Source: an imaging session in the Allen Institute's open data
# A film on a loop shifts activity between two groups of inhibitory cells in visual cortex

When a mouse watches the same 81-second film over and over, its cortical inhibitory neurons do not simply tire. In this recording from primary visual cortex, about a tenth of them became more active over the first six viewings and stayed that way. About a fifth, mostly near the cortical surface, became quieter. When new films returned, both changes reversed within the first minute.

The two groups differed in other ways too. The cells that gained with repetition followed the film closely and were little affected by running. The cells that lost were slow and strongly tied to the animal's movement. The typical interneuron showed almost no effect of repetition, so an average over the population would have hidden the exchange. All of this comes from one session in one mouse, with one repeated film.

## The circuit and the experiment

Cortical inhibition comes from several families of interneurons. Parvalbumin cells inhibit the cell bodies of excitatory neurons. Somatostatin cells inhibit their dendrites, and also inhibit other interneurons. VIP cells mainly inhibit somatostatin cells. Neurogliaform cells, common in layer 1, spread slow inhibition over the dendritic tips where feedback from other areas arrives. Which family is active therefore helps decide which inputs an excitatory neuron can respond to.

In this five-month-old female mouse, inhibitory neurons of all families were targeted with the calcium indicator jGCaMP8s. A two-photon microscope followed 594 of them in eight planes, 40 to 320 µm deep, spanning layer 1 and layer 2/3. Each plane was 400 µm wide and was imaged 9.5 times a second. The family of each cell is unknown. "Activity" here means a cell's fluorescence after subtracting the glow of the surrounding fibres, called neuropil. Percentages refer to that fluorescence, not to spike rates.

The mouse had no task. It watched 28 different films over 26 minutes, then one film 20 times in a row over 27 minutes, then 27 more films over 24 minutes. "New" means not shown earlier in the session. The content of the films was not available, so the features that drove the cells cannot be named. The mouse was head-fixed on a wheel and ran in 354 bouts, typically about 5 seconds long. It ran for 79% of the first block, 58% of the second and 45% of the third.

## Repetition strengthens one group and weakens another

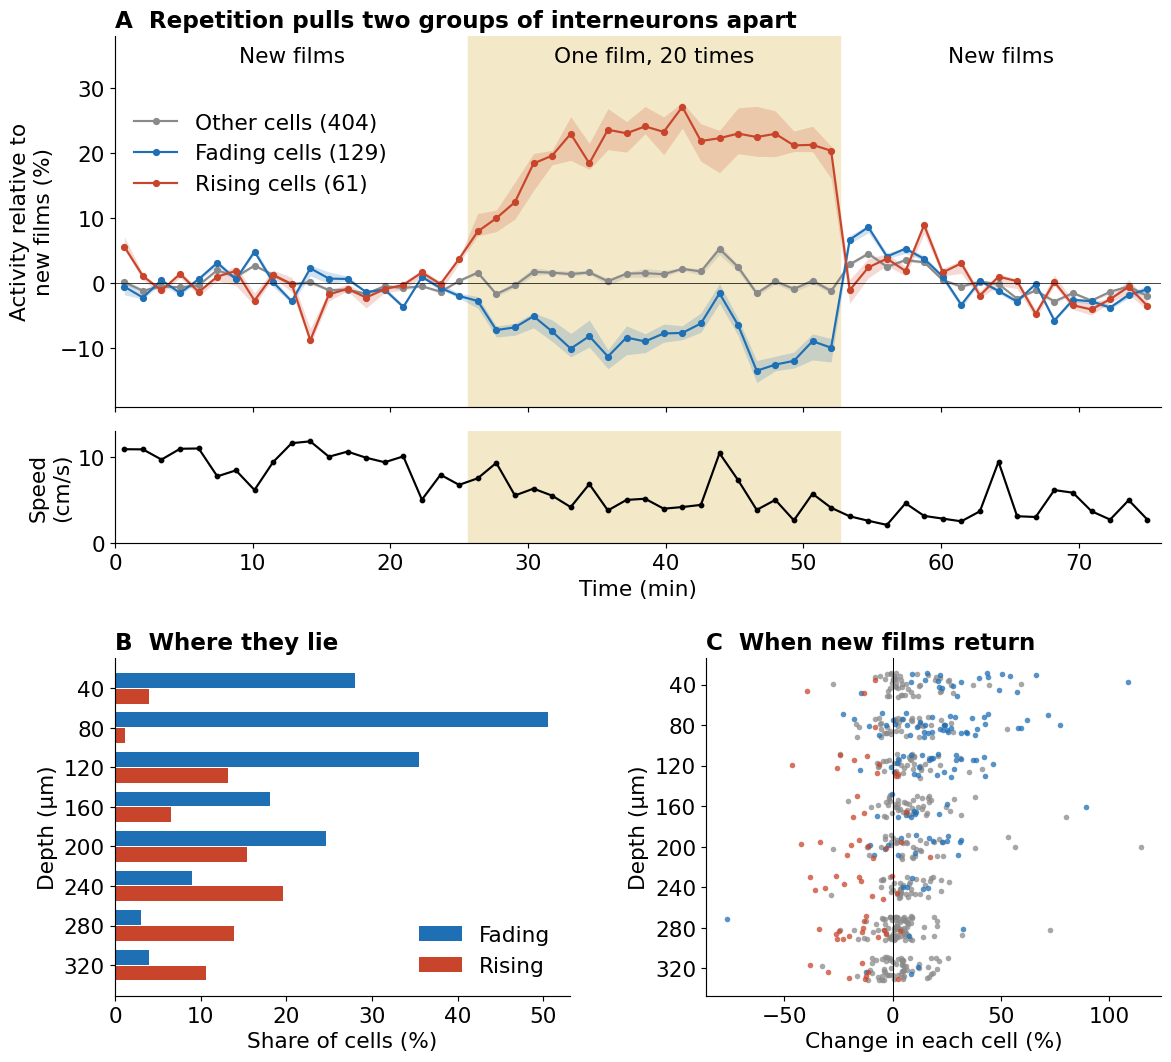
During the first 26 minutes, before any film had repeated, the interneurons already fluctuated in loose groups. Six groups were distinguished from that period alone, and two were singled out afterwards because they changed most. I call these the rising cells (61, or 10%) and the fading cells (129, or 22%). Panel A follows the median cell of each, after allowing for running and slow focus drift.

Rising cells were 8% above their new-film level on the first viewing of the repeated film, which may just reflect its content. The content then stayed fixed while they kept climbing, to roughly 20% over viewings 6 to 20. The climb had a time constant of about 2.6 viewings, or three and a half minutes. Fifty of the 61 cells ended above their own first-viewing level, and the median change per cell was 10%.

Fading cells went the other way. They were 3% below their new-film level on the first viewing, 7% below on the second and roughly 10% below over viewings 6 to 20. Of the 129 cells, 102 declined. The other 404 cells, taken together, moved by about one percentage point, although one group among them faded weakly.

The groups lay at different depths (panel B). Fading cells made up 39% of the interneurons at 40–120 µm, but only 3% at 280–320 µm. Rising cells were nearly absent from the top two planes, at 4 of 160 cells, and made up 14% of the cells from 200 µm down. Depth alone did not explain the result: random sets of cells from the same planes never changed as much, in 2,000 draws.

Other work suggests who these cells might be. Somatostatin cells in layer 4 of visual cortex grow more active as a grating becomes familiar over days, while parvalbumin cells grow less active (Hayden and colleagues, 2021). VIP cells are driven by novel images and suppressed by familiar ones (Garrett and colleagues, 2020). Layer 1 neurogliaform-like cells in auditory cortex respond less to sounds that have been repeated without predicting anything (Abs and colleagues, 2018).

My guess is that the rising cells are mainly somatostatin cells, and the fading cells, being so superficial, a mixture of neurogliaform and VIP cells. If so, a shift resembling the one seen over days can begin within minutes of passive viewing.

## New films reverse the shift

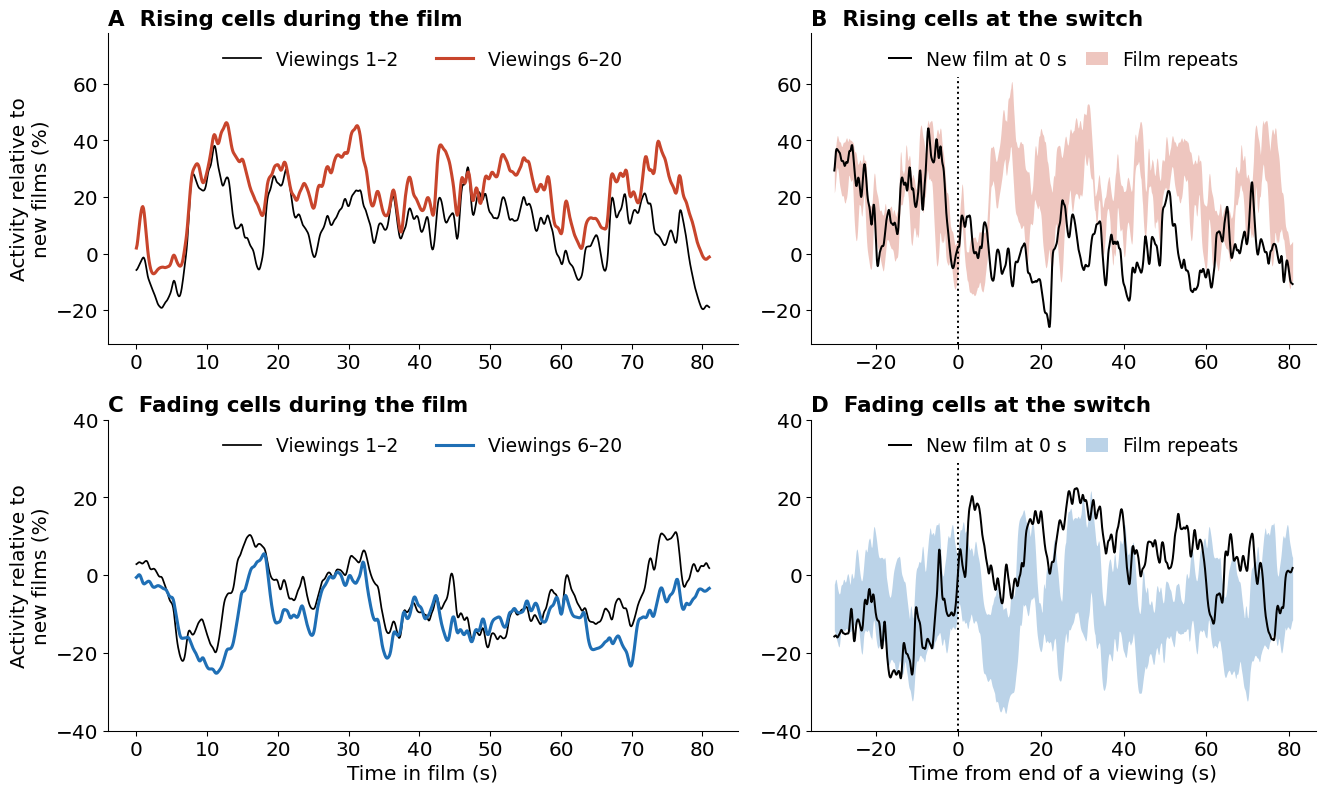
Rising cells did not gain only at their favourite scenes (panel A). As a group they added about 12 percentage points in both the most and the least effective quarter of the film. Individual cells leaned somewhat towards their own preferred scenes, gaining a median of about 9 points there and 6 in their weakest. Fading cells kept their profile, and were lower through 80% of the film (panel C).

The extra activity nonetheless depended on what was being shown. In panels B and D, the shaded band is the range over the last ten viewings, and the black line is the one occasion when a new film came instead. Rising cells fell below their usual range about 7 seconds into the new film, when the familiar one would normally have driven them. Fading cells rose within the first few seconds. These timings come from a single switch and depend partly on the scenes involved.

Between the five minutes before the switch and the five minutes after it, rising cells fell by a median of 14%, and 52 of 61 went down (panel C of the first figure). Judging from the first viewing, film content could explain about 40% of that fall. Fading cells rose by 18%, and 112 of 129 went up. The other cells rose by 4%. At no other point in the session did the rising group fall by more than about 5%, or the fading group rise by more than about 6%.

These values allow for running, which slowed a little at the switch, from 4.4 to 3.1 cm/s. The reversal appeared both while the mouse ran (−17% and +18%) and while it stood still (−12% and +19%). Neuropil does not account for it, since the fibres around both groups brightened by only 1–3%. Without neuropil subtraction the changes were smaller, −5% and +10%, but still opposite.

Focus drift is the most serious rival. Over the session 43% of cells changed in brightness more than twofold, half up and half down, as expected if the tissue slid through the focal plane. Yet rising cells dropped at the switch whether they were drifting brighter (−16%) or dimmer (−13%), and fading cells jumped in both cases (+26% and +15%). Drift therefore cannot explain the abrupt reversal.

The size of the gradual build-up is less certain. Depending on the course assumed for the drift, rising cells levelled off 14–25% above their new-film level and fading cells 9–16% below it. The plotted rise lies near the top of its range. Without neuropil subtraction the rising cells climbed by only about 2 points.

The mouse supplied its own test of arousal. During the fourteenth viewing it ran at 10.4 cm/s, against 4.4 on nearby viewings. Fading cells, with no allowance made for running, rose by 21%, about as much as they later did for new films. The other cells rose by 10%, while rising cells held their elevated level to within 1%. Fading cells are thus not pure novelty detectors, and a change of arousal without running could explain part of their behaviour.

A general increase in the rising cells' excitability should have carried over into the new films. Stronger scene-specific inputs may contribute, but do not easily explain the gain during a cell's weakest scenes. One possibility is that rising cells receive a steady extra drive for as long as the circuit recognises its input. Another is that they are released from inhibition by the fading cells.

## Rising cells follow the film, fading cells the animal

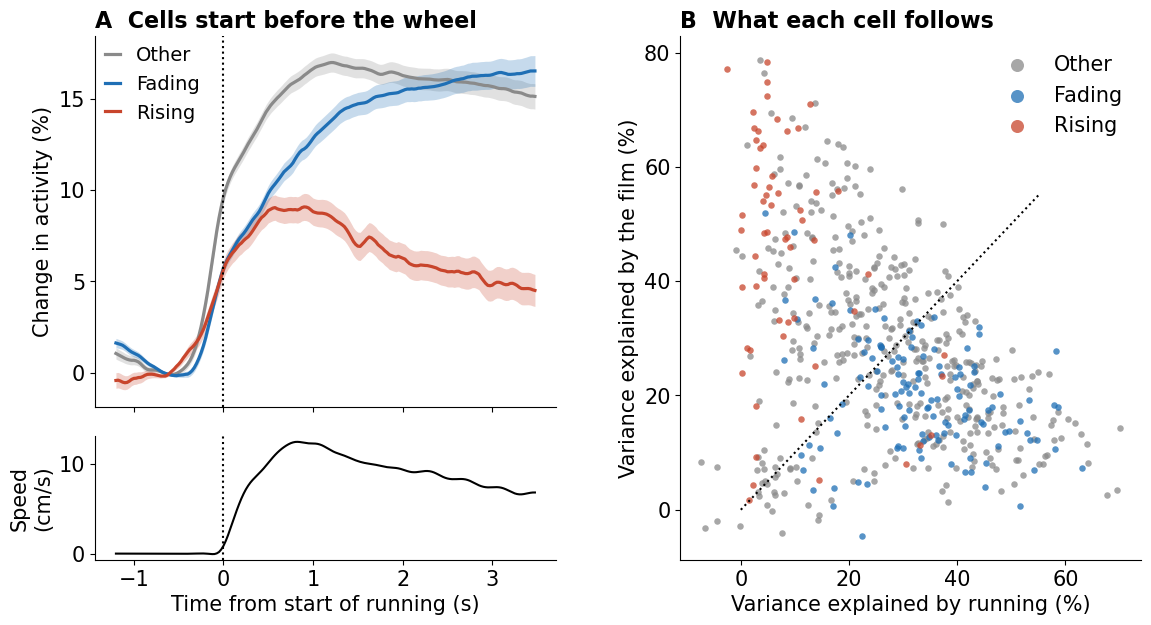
For the median interneuron, vision and movement mattered about equally. On viewings held out from the estimate, the film predicted 26% of the variance in its activity, running predicted 27%, and the two together 59%. Individual cells were spread widely between these influences (panel B).

Rising cells sat at the visual end, with 48% predicted by the film and 5% by running. Fading cells leaned the other way, at 19% and 33%. They were also slower. Their fluctuations took 3.2 seconds to lose half their correlation with an earlier moment, against 1.5 seconds in rising cells. That difference could lie in firing or in how the cells clear calcium.

The division was in place before any repetition. The way a cell fluctuated with its neighbours during the first 26 minutes predicted its change at the switch, nearly half an hour later, with a rank correlation of 0.75 in planes held out from the prediction. Changes at seven other times were less predictable, at 0.29 to 0.53. Repetition seems to act on standing divisions within the circuit, as expected if cell type or fixed wiring decides each cell's part. The groups were not sharply bounded, however. They are best seen as the ends of a continuum.

## The two groups share little activity

If one group inhibits the other, their chance fluctuations should be opposed as well. There is some sign of this. With the film's average effect and running set aside, the two groups correlated at about −0.3, and the sign was negative on virtually every viewing. The other 14 pairings among the six groups were all positive, from 0.07 to 0.70.

The opposition was fragile. Without neuropil subtraction the correlation was +0.1 to +0.2, although still by far the lowest of any pairing. During the last block of new films, where the visual drive cannot be set aside, it was +0.11. The safe conclusion is that these two groups, which were defined by their differing fluctuations, share less activity than any others.

Somatostatin cells are known to control the sensory responses of layer 1 interneurons in auditory cortex (Abs and colleagues, 2018), and somatostatin and VIP cells inhibit each other. Such connections, working against a shared excitatory drive, could produce this pattern. Separate inputs to the two groups could produce it too.

## Nearly every interneuron joins a run, starting before the wheel moves

Running was accompanied by higher activity in 565 of the 594 cells, and by lower activity in only five. Across 275 starts from rest, the population began to rise about 0.3 seconds before the wheel turned. It had covered half of its eventual 15% increase by the time the wheel registered movement.

The groups then parted (panel A of the figure above). Rising cells peaked at about 9% within the first second and sank partway back while the mouse was still running. Fading cells kept climbing for about three seconds, to about 16%. Running also enlarged the swings in fluorescence that the film produced, by a median factor of 1.3 among the 470 cells reliable enough to compare in both states.

Movement of the brain is an unlikely cause. Cells that brightened with focus drift and cells that dimmed should respond oppositely to a vertical shift, yet both increased at the start of a run, by 16% and 14%. The neuropil, itself made of inhibitory fibres, rose as well, so a cell's own part cannot be cleanly separated from its surroundings. Discarding everything a cell shares with its neuropil, real signal included, cuts the variance predicted by running from 27% to 6% and leaves the film's share intact.

Running is known to activate VIP, somatostatin and parvalbumin cells together during visual stimulation (Pakan and colleagues, 2016). The near absence of suppressed cells is more surprising, because some interneuron types prefer quiet, synchronised brain states (Bugeon and colleagues, 2022). This mouse typically paused for under four seconds and may seldom have reached such a state.

The cells led the wheel, but not necessarily the body. The tissue appeared to start shifting just as early, so the mouse was probably already moving. The rise could reflect a motor command, feedback from posture, or arousal. Acetylcholine remains a candidate: cholinergic axons lagged running by about half a second in one study (Yogesh and Keller, 2024) but became active before walking in another (Collins and colleagues, 2023).

## The pattern across interneurons identifies each second of the film

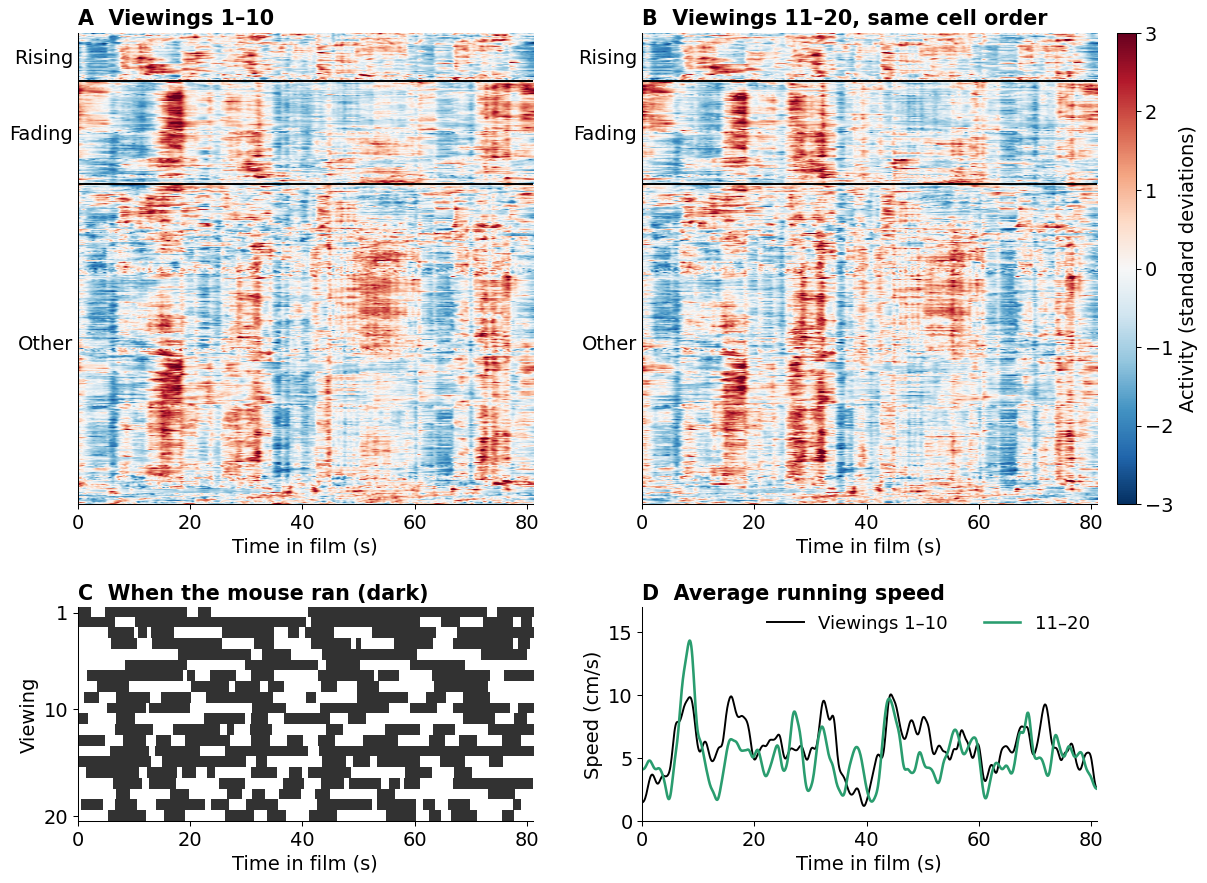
Virtually every cell repeated its response to the film better than chance, and the responses were broadly shared (panels A and B). Three common time courses accounted for about 62% of the repeatable signal. Cells 20–60 µm apart across the cortical surface were only a little more alike than cells over 300 µm apart, with correlations of 0.22 and 0.17.

The differences between cells still carried a great deal. On a held-out viewing, with shared fluctuations discounted, the pattern across the population identified which of the film's 81 seconds was on screen 97% of the time, where chance is about 1%. It did so during running (98%) and at rest (95%). Twenty randomly chosen cells managed about half the seconds. The population's average activity managed only 2%. That average mostly reported the animal's behaviour, with running predicting 63% of its variance and the film 21%.

Preferences largely survived the repetition. A cell's profile over the first five viewings matched its profile over the last five with a median correlation of 0.73, compared with 0.83 for equally large sets mixing early and late viewings. Patterns from the first five viewings still identified 86% of the seconds in the last five.

Repetition therefore changed how active the cells were while mostly preserving which scenes they preferred. The likely basis is that each interneuron pools many nearby excitatory cells. Pooling would make the responses similar, while stable biases in each cell's inputs would keep the scenes distinguishable.

## The film also nudges the mouse

Although nothing was rewarded, the mouse tended to run at particular moments of the film (panels C and D). Five seconds in, it was running on 6 of the 20 viewings, and at nine seconds on 18. At 40 seconds it was running on about a quarter of them, and four seconds later on nearly all. These moments were picked as the most striking, but the locking across the whole film also exceeded all of 5,000 random time shifts. The average speed profiles of the first and last ten viewings correlated at 0.56.

The effect was confined to a few moments, and the film predicted only about 2% of the variance in speed on a single viewing. Presumably certain scenes startle the animal or invite movement. Because almost all interneurons respond to running, such scenes can reach them twice, once through vision and once through the movement they provoke. Running cannot explain the precise code for the film, since on its own it identified only 4% of the seconds.

## What remains open

The screen was blank for only a few seconds at either end of the session, too briefly to compare spontaneous with evoked activity. The repeated film never came back after the new ones, so it is unknown whether the rising cells held a memory of it or would have had to climb again. Pupil measurements were not available, and excitatory cells were not recorded.

What the session shows is that, within a few minutes of one film repeating, activity shifted among interneurons, away from slow, superficial cells tied to movement and towards deeper cells tied to the image. If the guessed identities are right, a familiar scene hands more control of the excitatory cells' dendrites to somatostatin cells, and a new scene hands it back.

